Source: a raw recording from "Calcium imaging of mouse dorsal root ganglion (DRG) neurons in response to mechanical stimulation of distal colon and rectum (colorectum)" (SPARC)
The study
The authors image mouse dorsal root ganglia (DRG) ex vivo, still connected to the colorectum, to characterise the responses of colorectal sensory neurons to mechanical and chemical stimuli and map where these neurons lie.

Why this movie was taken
One of many recordings across ganglia, mice and stimuli; not selected for its content, so it may be uneventful. It shows the T13 DRG of a male mouse (17.2 weeks, saline group). VGLUT2 sensory neurons express GCaMP6f (brighter when calcium rises); widefield. Stimulus, read from the file name: fluid flow along the colorectal lining (mucosal shear); onset times not recorded. Only a small share of a ganglion's neurons serve the colon. Top panel: fluorescence as deposited, reduced in size. Bottom panel: same field, aligned, each spot's rise over baseline relative to its surroundings (black none, white 4%), lightly smoothed; it hides whole-field changes, and movement, focus shifts or debris can light it up. Rings or crescents during shifts are probably dust. 175 frames, about 0 to 35 s (timed from this mouse's other recordings); one in 12 of 2100 kept, so brief events may be missed. Scale unknown.

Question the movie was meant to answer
Do any neurons in this ganglion change calcium during the recording with mucosal shear, and if so, which and when?

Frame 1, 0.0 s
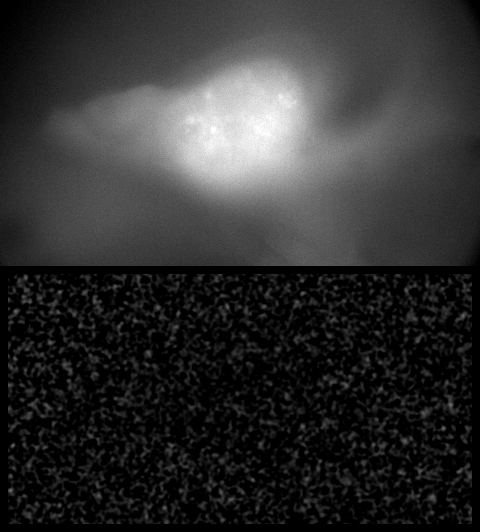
The T13 ganglion holds the cell bodies of sensory neurons, each with one axon branch to the periphery and another to the spinal cord. Its VGLUT2 neurons, mostly glutamatergic afferents, carry GCaMP6f, so the packed somata make the ganglion a bright swelling, with dimmer tapering tissue, probably nerve or root, leading away from it. Thoracolumbar ganglia are known to supply the colon through the splanchnic nerves. Flow along the lining should bend endings in or near the mucosa and open mechanically gated channels; if the depolarisation reaches threshold, spikes travel to the ganglion and invade the soma, where voltage-gated channels admit calcium. GCaMP6f would then brighten that soma within a fraction of a second and fade over roughly a second once firing stops. Because few neurons here serve the colon, a true response should be one or a few isolated cells, not the whole ganglion.

The ganglion now appears to be at rest. Several somata, in clusters on both sides of the ganglion, stand out above the haze, but this probably reflects more indicator, higher resting calcium or a position nearer the focal plane, not firing. The map of rises shows only fine speckle, equally present outside the ganglion, and no soma-sized spot. Silence here cannot tell us whether flow has begun.

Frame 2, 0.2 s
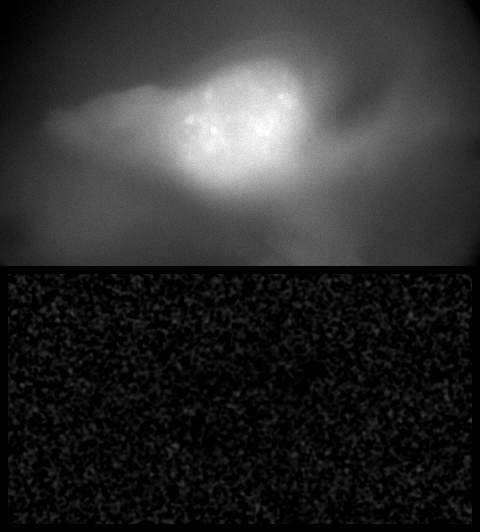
The ganglion's neurons stay at rest over this fifth of a second. No soma gains calcium above its surroundings: the map holds only fine speckle, weaker than before over the ganglion and the surrounding tissue alike, so the drop is noise and not biology. The same clusters of brighter somata keep their places and their contrast against the haze.

GCaMP6f rises within tens to hundreds of milliseconds of a spike burst, so a strong burst early in this interval should already show as a soma-sized spot. One or two spikes, or firing in a soma deep in the haze, could still go unseen. The quiet therefore fits either flow that has not started or colonic afferents still below threshold, and it gives a resting reference for later frames.

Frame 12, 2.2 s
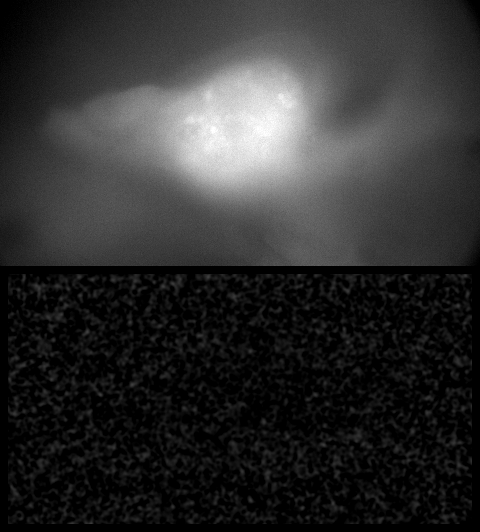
The ganglion's neurons stay quiet through these two seconds: no soma gains calcium, and the brighter somata keep their places without a matching rise in the map. The faint speckle changes from moment to moment and never settles into a cell-sized spot. It is, if anything, weaker over the ganglion, where more light makes the fractional noise smaller, so a moderate response in a superficial soma should be easy to pick out here.

The interval is longer than a typical GCaMP6f rise, so it argues against any strong, maintained new firing in the neurons near focus. Steady firing already under way could be hidden in the baseline, but that is unlikely, since uninjured DRG neurons in other preparations are mostly silent without a stimulus. The constant brightness of the clustered somata therefore still fits high indicator content or raised resting calcium. Whether the flow has begun remains unknown.

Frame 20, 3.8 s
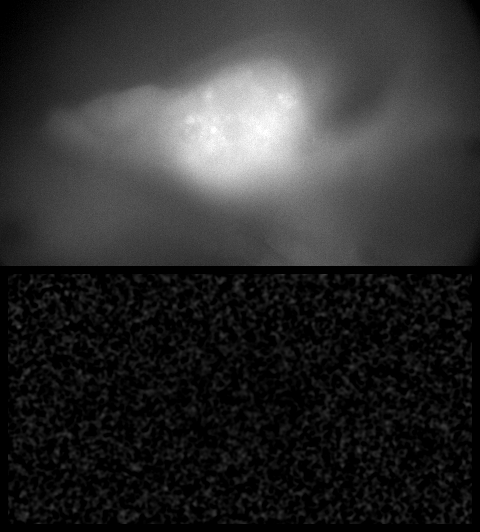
The ganglion's neurons remain at rest, now for nearly four seconds. The speckle in the map keeps rearranging and no patch over the ganglion grows into a soma-sized spot. The clustered somata keep a steady contrast against the haze, so nothing suggests calcium entry in them.

This silence is not surprising for a thoracolumbar ganglion. In single-fibre recordings from mouse colon, mucosal afferents made up about 4% of mechanosensitive splanchnic units but about 25% of pelvic ones, and units answering both stroking and stretch were found only in the pelvic supply, whose somata lie in lumbosacral ganglia [PMC6288476]. Many splanchnic afferents instead end in the serosa or mesentery and respond to strong probing, which gentle flow would probably not supply. T13 may therefore hold very few shear-sensitive cells, perhaps none near focus. Flow that has not yet started would look the same.

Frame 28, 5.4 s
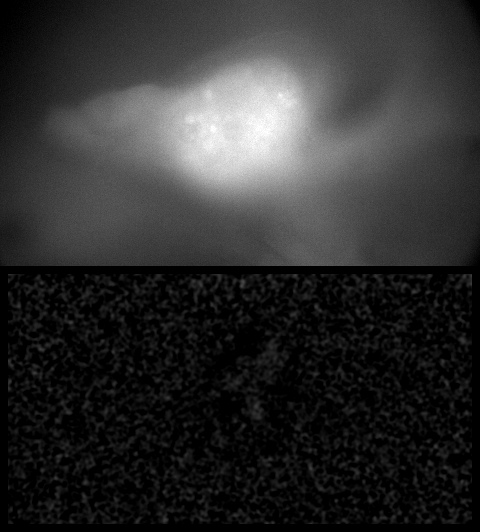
The ganglion gives its first organised change: by 5.4 s a faint, irregular band of rise runs through its interior, from near the cluster of brighter somata on the nerve-free side toward the middle, with a second weak patch deeper in. It was absent through 4.8 s and at most barely hinted at by 5.2 s.

Its form argues for movement rather than firing. The band is wider than one soma and has no round outline, and its rise of about 1% is flanked by equally strong losses, which spiking would not produce. At the same moment the whole ganglion jumps sideways by roughly a tenth of a bright soma's width. A band of the same shape, in the same place, also appears several times in another recording of this ganglion, probably made during distension of the colon, where it comes and goes beside a neuron that stays brightly active. Several out-of-focus neurons firing together remain conceivable, but a nudge or tilt of the ganglion is much the better explanation. Flow tugging the attached tissue could cause it, and so could bath drift.

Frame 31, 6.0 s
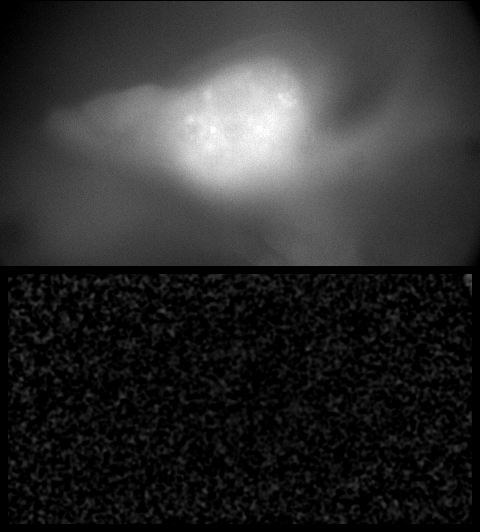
The ganglion loses its faint band of rise almost at once. In the fluorescence it lasted a single view; the weak remnant in the map at 5.6 s is only the map's smoothing in time, and by 5.8 s the interior is back to speckle, where it stays at 6.0 s. No part of the band sharpened onto a round soma, so no neuron can be credited with a response.

A loss within 0.2 s is quicker than a soma clears calcium: in lumbosacral ganglia of the same kind of preparation, GCaMP6f usually took 1 to 2 s to return to baseline [PMC6513768]. Over the same interval the ganglion, which had jumped slightly as the band appeared, settles back close to its earlier place in the recording, while the somata keep their brightness relative to their surroundings. This strengthens the movement reading. Flow tugging on the attached colorectum could do this, but so could bath drift, so it does not date the stimulus.

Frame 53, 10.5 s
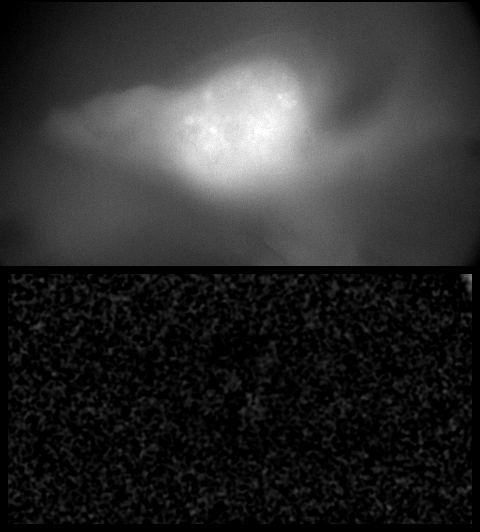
The ganglion's neurons show no convincing calcium response over these 4.5 s. Its interior gains only a faint streak at 8.2 s, gone by 9.1 s, and a weak, ragged patch in the middle at 10.5 s, beside an unusually dark area. Both barely exceed the speckle, and neither settles onto a round soma.

The 10.5 s patch repeats the pattern of the 5.4 s band in weaker form, in the same part of the ganglion and again with a loss beside the gain. The bright somata keep the same contrast as before, so neither calcium entry nor a clear change of focus shows in them. A pattern that returns in the same place, with paired gains and losses, fits the tissue being nudged again better than spiking, perhaps by flow, bath movement or contraction of the attached colon, though this view cannot tell which. Weak firing in deep, blurred neurons remains possible; a patch that persists on one soma in the next moments would favour it.

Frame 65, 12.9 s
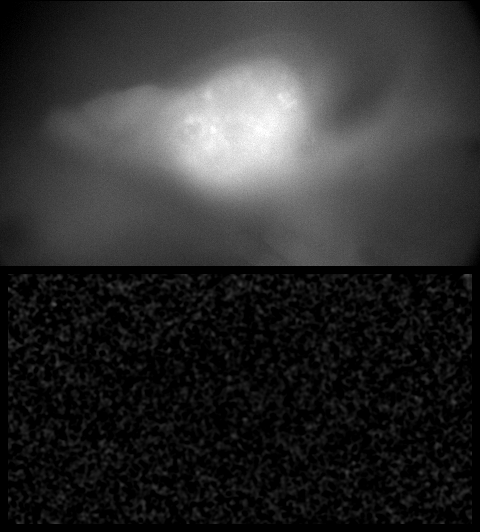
The ganglion's neurons are back at rest, and the test set at 10.5 s goes against firing. The ragged patch in the middle is gone by 10.9 s and does not return through 12.9 s, and at no point does a rise settle on one soma. A soma that had fired a burst would usually still be clearing calcium 0.4 s later, though a signal this weak could sink into the noise sooner.

The bright somata themselves are unchanged. Those at the edge away from the nerve keep their contrast, and on the nerve side a few bright profiles form a ragged ring around a darker centre, an arrangement present since the start. The dark centre could be a neuron with little GCaMP6f, or a nucleus, from which the indicator is normally excluded. Nearly 13 s in, no shear-responsive neuron has been identified, and whether flow has begun is still unknown.

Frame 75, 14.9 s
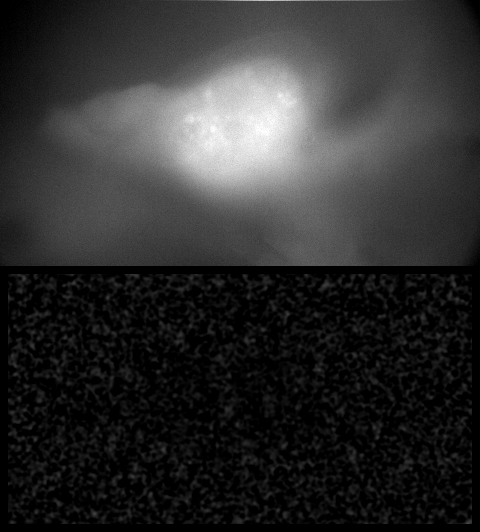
The ganglion's neurons stay at rest for another two seconds, with no soma gaining calcium. The map keeps only shifting speckle from 13.3 to 14.9 s. The faint grains over the middle of the ganglion at the end are weaker than the speckle outside and do not form a cell.

The resting somata hold their brightness. At the edge away from the nerve the cluster is as distinct as before, and the two brightest profiles on the rim of the nerve-side ring still stand about 9% and 11% above the haze, as they did at the start. This constancy argues for fixed indicator content, resting calcium or depth, not for firing. The rim consists of several separate profiles, which slightly favours small neurons around a poorly labelled one over one cell with a dark nucleus.

Any colonic afferents in focus are therefore either not yet stimulated or not driven strongly enough to show; the frames cannot separate these.

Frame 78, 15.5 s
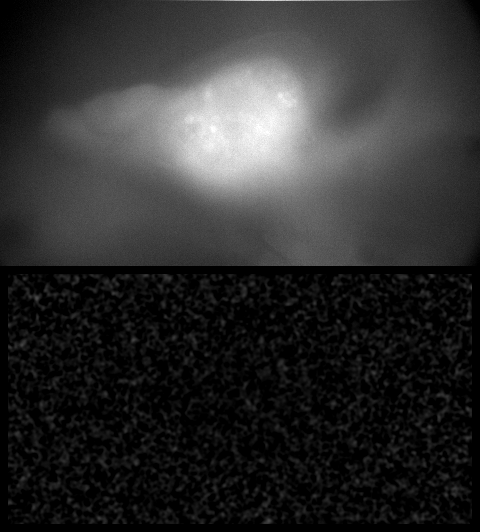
The ganglion's neurons stay at rest through these 0.6 s: the map shows only speckle that rearranges from moment to moment, still weakest over the ganglion, and no soma gains calcium. The faint grains seen over the middle at 14.9 s do not persist, so they were noise rather than the start of a response.

The profiles on the nerve-side ring keep their contrast to within half a percent or so. They neither light their places in the map nor fade, so a high GCaMP6f content, raised resting calcium or a position near focus explains their brightness better than a burst. This short silence adds little about shear, because the flow may not have started.

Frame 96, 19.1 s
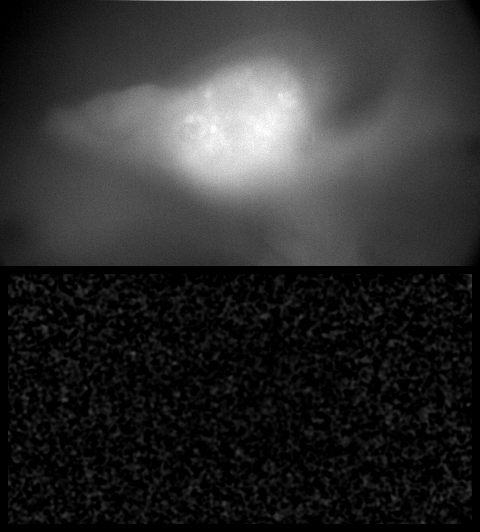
The ganglion's neurons give no certain response over these 3.6 s, but the interval holds two faint events. From 17.1 to 17.7 s a ragged patch of rise lies over the interior, wider than a soma and without an outline. It sits where the 5.4 s band had its dark flank, so it fits another small nudge, perhaps in the opposite sense, better than calcium.

The second is smaller but better placed. At 17.3 s one soma, between the ganglion's middle and its nerve-free side, gains about 0.7% over its surroundings and falls back to about 0.2% by 17.9 s. The sudden onset and fading suit one or a few spikes, and the same soma responds strongly in a separate recording of this view, probably made during distension. But about 1 in 100 sites in the ganglion shows as good a rise by chance at some time, and as many show an equal fall, and the patch overlaps it in time. It is a candidate, not a response.

The bright clusters on both sides keep their contrast. Other colonic afferents here may be few, out of focus, below threshold or not yet stimulated.

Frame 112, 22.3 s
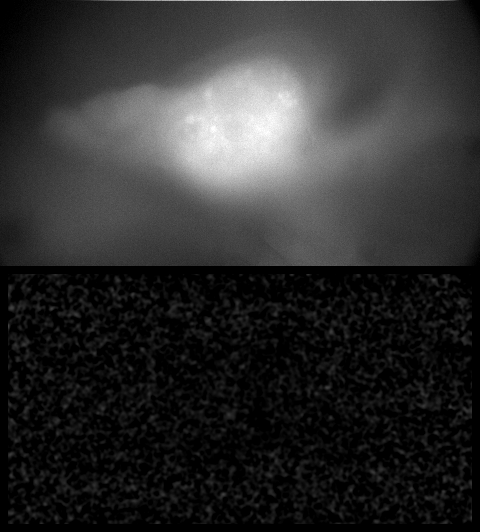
The ganglion's neurons stay at rest for another 3.2 s, and no soma gains calcium. The map holds only rearranging speckle through 22.3 s. A faint smudge in the ganglion's interior at the end, beside a slightly darker area, is no stronger than the flicker and has no cell outline.

The bright somata on both sides keep the contrast they had at 19.1 s, so neither a dip and recovery of calcium nor a useful change of focus can be read from them. The soma that flickered at 17.3 s does not brighten beyond its usual noise again, which leaves that event unconfirmed.

Superficial somata remain well placed to reveal a burst, so this silence counts against strong firing in them, though not against weak or deep activity.

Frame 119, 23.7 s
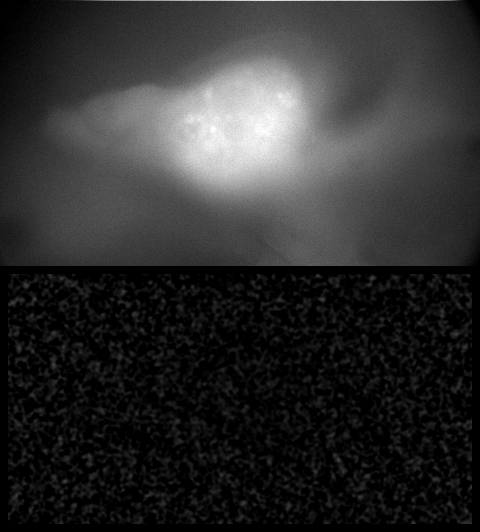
The ganglion's neurons stay at rest for another 1.4 s, and no soma gains calcium. The faint smudge in the interior at 22.3 s has dissolved into rearranging speckle by 22.5 s and does not return, so it was probably noise rather than the start of a response. The somata on both sides hold their contrast, with the nerve-side ring still resolved into separate profiles, so the ganglion is steady and superficial cells remain in view.

This steadiness makes the silence a little more informative. Mucosal afferents typically answer light stroking with only a brief burst [PMC6288476], but the calcium left by a strong burst usually outlasts the 0.2 s between most of these views, so it should have left a soma-sized spot. One or two spikes could still be missed. The frames still cannot say whether flow is reaching the colon's lining.

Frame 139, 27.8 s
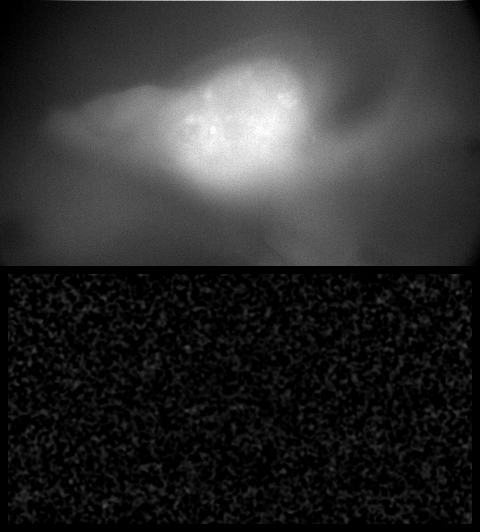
The ganglion shows one organised change in these 4.1 s, but no soma gains calcium. At 27.0 s a faint diagonal band of rise crosses its interior, running from the nerve-free side toward the middle beside darker areas, with a weak smudge on the nerve side. Only traces are left at 27.2 s, and the band is gone by 27.8 s. It has the shape and place of the 5.4 s band, is wider than a soma and lasts about one view, so another nudge of the ganglion explains it better than firing.

The bright somata do not take part. The profiles around the nerve-side ring and the cluster at the far edge keep the contrast they have had since the start, which further favours GCaMP6f content, resting calcium or depth as the reason they stand out.

Firing sustained over a second or more in a superficial afferent would probably have shown, whereas one or two spikes could be missed. About four fifths of the recording has now passed without an identifiable response to shear.

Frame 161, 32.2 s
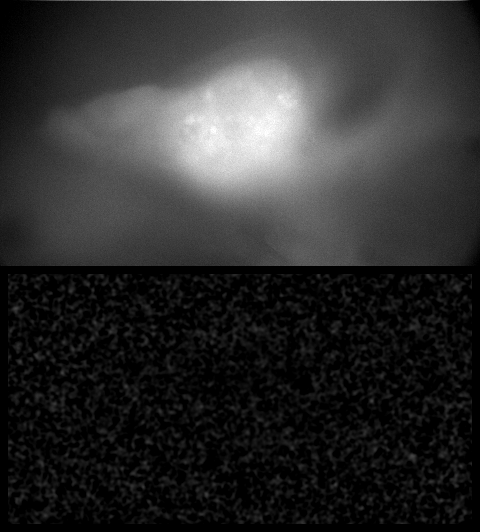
The ganglion's neurons stay at rest for another 4.4 s, and no soma gains calcium. The map holds only rearranging speckle through 32.2 s, with no grain persisting on a cell, and the flicker is at least as strong over the nerve and surrounding tissue as over the neurons.

The resting pattern is stable. The two brightest profiles on the nerve-side ring, one facing the ganglion's middle and one on the rim away from it, keep the same ranking and contrast as at 14.9 s, and the far cluster is no more than marginally changed. Constant differences of this kind fit somata that differ in GCaMP6f content, resting calcium or depth, which these frames cannot separate, and they give no sign of neurons gaining or clearing calcium.

Sustained firing in superficial cells would probably have shown, but brief or deep activity could be missed, and flow onset remains unknown.

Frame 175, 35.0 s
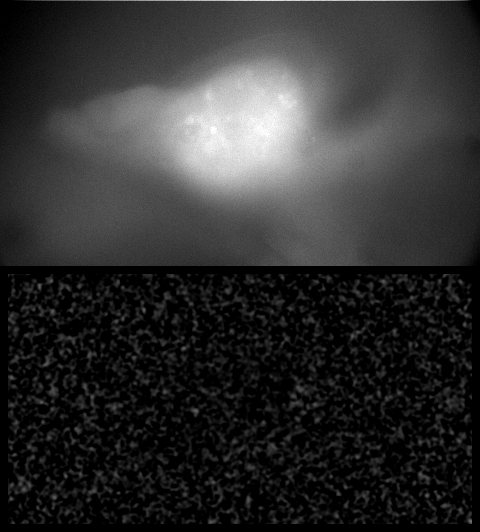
The ganglion's neurons end the recording without a certain response. The speckle strengthens at 35.0 s, but over the nerve and surrounding tissue as well, so most of it is noise from having fewer frames to smooth at the recording's end. The one patch that exceeds it lies at the edge facing away from the nerve, next to dark specks that may be debris. It is faintly present at 34.8 s and reaches about 0.9% at 35.0 s. The recording stops before a fading calcium signal could be told from noise or movement. A weak streak in the interior around 33.6 to 34.2 s has no cell outline.

The profiles on the nerve-side ring keep their order and contrast to the end.

Across 35 s, no neuron can be credited with a response to shear. The bands at 5.4 and 27.0 s and the patch at 10.5 s were most likely movement, and the 0.7% flicker of one soma at 17.3 s is the only cell-sized candidate. Strong, sustained firing in superficial somata is unlikely, but brief, weak or deep firing could be missed. Without the flow's onset, this is not proof that T13 lacks shear-sensitive afferents.

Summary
The T13 ganglion houses the somata of sensory neurons whose peripheral axons can reach the colon. If flow bends endings in the lining enough to fire them, spikes should invade a few somata, admit calcium and brighten GCaMP6f there within tens to hundreds of milliseconds, then fade over 1 to 2 s, as in lumbosacral ganglia of a similar preparation [PMC6513768].

No soma clearly did this in 35 s. The neurons were quiet from 0 to about 5 s, with clusters of brighter somata already present at rest. At 5.4 s a faint band of rise, wider than a cell and flanked by losses, crossed the interior for a single view as the ganglion jumped slightly. A weaker version appeared at 10.5 s and another band at 27.0 s. At 17.3 s one soma gained about 0.7% and faded within about 0.6 s, too weak to separate from noise. The bright somata kept nearly the same contrast from start to end, so they show neither firing nor a clear drift through focus. The stronger speckle at 35.0 s spans the field and is mostly noise.

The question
No neuron can be credited with a calcium change during this mucosal-shear recording. The movie answers the question partly. A local, soma-sized brightening of about 2% should have stood out and one of 1% might not, so strong new firing in well-resolved somata is unlikely. The 5.4 and 27.0 s bands are probably movement: the same band recurs in another recording of this ganglion, probably made during distension. The only cell-sized candidate is the soma at 17.3 s. It is interesting because the same cell responds strongly in that other recording, but about 1 in 100 sites shows as good a rise by chance. Brief bursts between kept frames, single spikes, deep cells and firing already in the baseline could be missed. Without the flow's onset, silence cannot be read as insensitivity to shear.

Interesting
1. T13 is not simply insensitive to shear. In another shear recording of this ganglion, with different somata in focus, one soma rose from about 20 s, peaked near 22.5 s and faded by about 26 s. Shear-sensitive cells are probably few and seen only when near focus (moderate confidence; its stimulus onset is also unrecorded). Imaging several depths with a logged flow onset, repeated, would test this.

2. The soma that flickers at 17.3 s may be a distension-sensitive afferent that flow drives to one or a few spikes, or the flicker may be noise (low confidence in a response). Reading its trace at the full frame rate, over repeated flow trials, would decide. Units sensitive to both stroking and stretch have been reported only in the pelvic supply of mouse colon [PMC6288476], so a true response in T13 would be unexpected.

3. The somata differ in resting fluorescence, and on the nerve side several bright profiles surround a centre 3 to 4% dimmer than its surroundings throughout. This could be small neurons around a poorly labelled one, or one cell with an indicator-free nucleus. I slightly favour the first, with low confidence. Confocal stacks with nuclear and neuronal stains would decide.

